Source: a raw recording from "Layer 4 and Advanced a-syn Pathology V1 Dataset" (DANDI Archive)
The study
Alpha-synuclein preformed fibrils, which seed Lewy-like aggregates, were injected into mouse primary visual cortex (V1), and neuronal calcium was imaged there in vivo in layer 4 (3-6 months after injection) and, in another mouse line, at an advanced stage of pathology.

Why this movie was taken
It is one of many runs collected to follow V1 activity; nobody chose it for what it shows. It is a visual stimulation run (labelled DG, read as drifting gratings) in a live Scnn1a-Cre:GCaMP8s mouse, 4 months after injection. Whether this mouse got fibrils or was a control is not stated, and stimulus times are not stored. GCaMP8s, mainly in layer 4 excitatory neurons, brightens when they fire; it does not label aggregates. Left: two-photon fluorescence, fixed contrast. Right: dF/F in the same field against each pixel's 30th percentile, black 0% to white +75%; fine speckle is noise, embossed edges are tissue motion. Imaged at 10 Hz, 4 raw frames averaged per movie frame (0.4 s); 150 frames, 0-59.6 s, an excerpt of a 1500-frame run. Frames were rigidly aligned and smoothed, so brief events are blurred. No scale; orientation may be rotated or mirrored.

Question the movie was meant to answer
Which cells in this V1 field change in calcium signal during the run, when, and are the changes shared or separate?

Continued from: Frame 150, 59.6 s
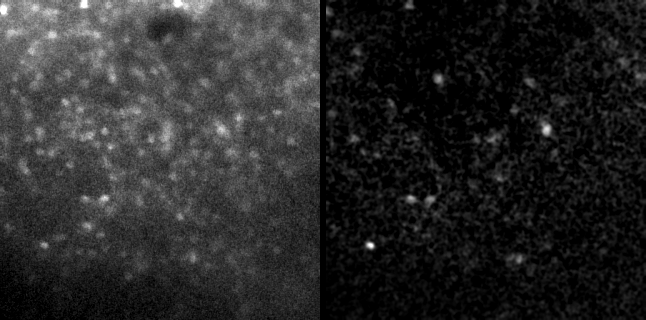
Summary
Layer 4 excitatory neurons in mouse V1 receive thalamic and local input. Their firing admits calcium, which brightens GCaMP8s; the signal fades as calcium is cleared. Here, sparse and changing sets of cells were active. From 0 to 13.6 s, single somata mostly rose and fell in turn, including a sustained cell in the sparsely labelled region (0-2.8 s), a brief vessel-side burst at 3.2 s and an abrupt burst at 11.2 s. Looser group episodes followed at about 14.4-19 s, 27.6-29 s, 33-38 s, 41.2-42.8 s and 52-58.8 s. Between them the field grew quieter, most clearly around 20.4 s, 39.6-40 s and 47.6-49.2 s, though isolated cells could fire then. Within episodes, members peaked and faded individually, and different cells dominated successive episodes. A diffuse signal accompanied many episodes, but at 46.0 and 50.4 s it rose with hardly any somata. In proportion the vessel brightened about four fifths as much as the tissue, so part of this signal is probably out-of-focus light or movement rather than local neuropil calcium. At 59.6 s another soma began firing while a neighbour changed little.

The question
The movie answers this partly. Scattered somata change in every part of the labelled field, and the changes are both shared and separate. Sharing exceeds chance: with each cell's trace shifted independently in time, the variance in the number of co-active cells falls about fourfold. Near-common onsets at 14.4-15.2, 27.6-28.4 and 52.0 s show it best; by 16.4 and 52.0 s the diffuse signal was too weak to explain it. Separate activity is clearest at 11.2, 24.8, 45.6-47.2 and 59.6 s, and in adjacent somata that moved in opposite directions at 18.4 s. Field-wide lifts at 12.8 and 25.6 s coincided with tissue shifts, so they are weak evidence of shared firing. A spontaneous-activity run from the same mouse, in what looks like the same field, shows similar diffuse lifts and similarly clustered episodes (up to 18 of 81 cells together, against 19 of 79 here), so sharing by itself is no sign of a grating. In other work, layer 2/3 ensembles likewise appear in both spontaneous and evoked activity [PMC8376248]. Without stimulus times, the movie cannot show which changes were visual; without a known treatment, it says nothing about pathology.

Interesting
First, some neurons stayed active for seconds, notably a sparsely labelled soma from about 52 to 59.6 s and a soma at the field edge raised from about 31.6 s to the end. This could mean sustained drive or raised excitability. The first long signal is fairly certain; the edge cell saturates the display and sits where motion matters most, so it is less so. The cause is unknown for both. Cell-attached recording, and comparison of event durations in fibril and control mice, would test it.

Second, close neighbours took turns: in the sparsely labelled pair, one spot was active without its partner at 18.4 and 41.6 s, and the partner persisted without it at 35.6 s. They are probably two cells with different tuning or inputs. I am fairly sure, though the spots are small. A z-stack would establish two somata, and repeated, time-stamped gratings would measure tuning.

Third, diffuse and somatic signals dissociated: the larger lift built after somata at 52-54.4 s, yet rose nearly alone at 46.0 and 50.4 s. Neuropil may carry input that recruits few local somata. Confidence is low, because the vessel brightened too and focus changes could mimic it. A calcium-independent reference label, such as dye-filled vessels [PMC7318612], with locomotion and pupil recording, would separate motion, arousal and input.

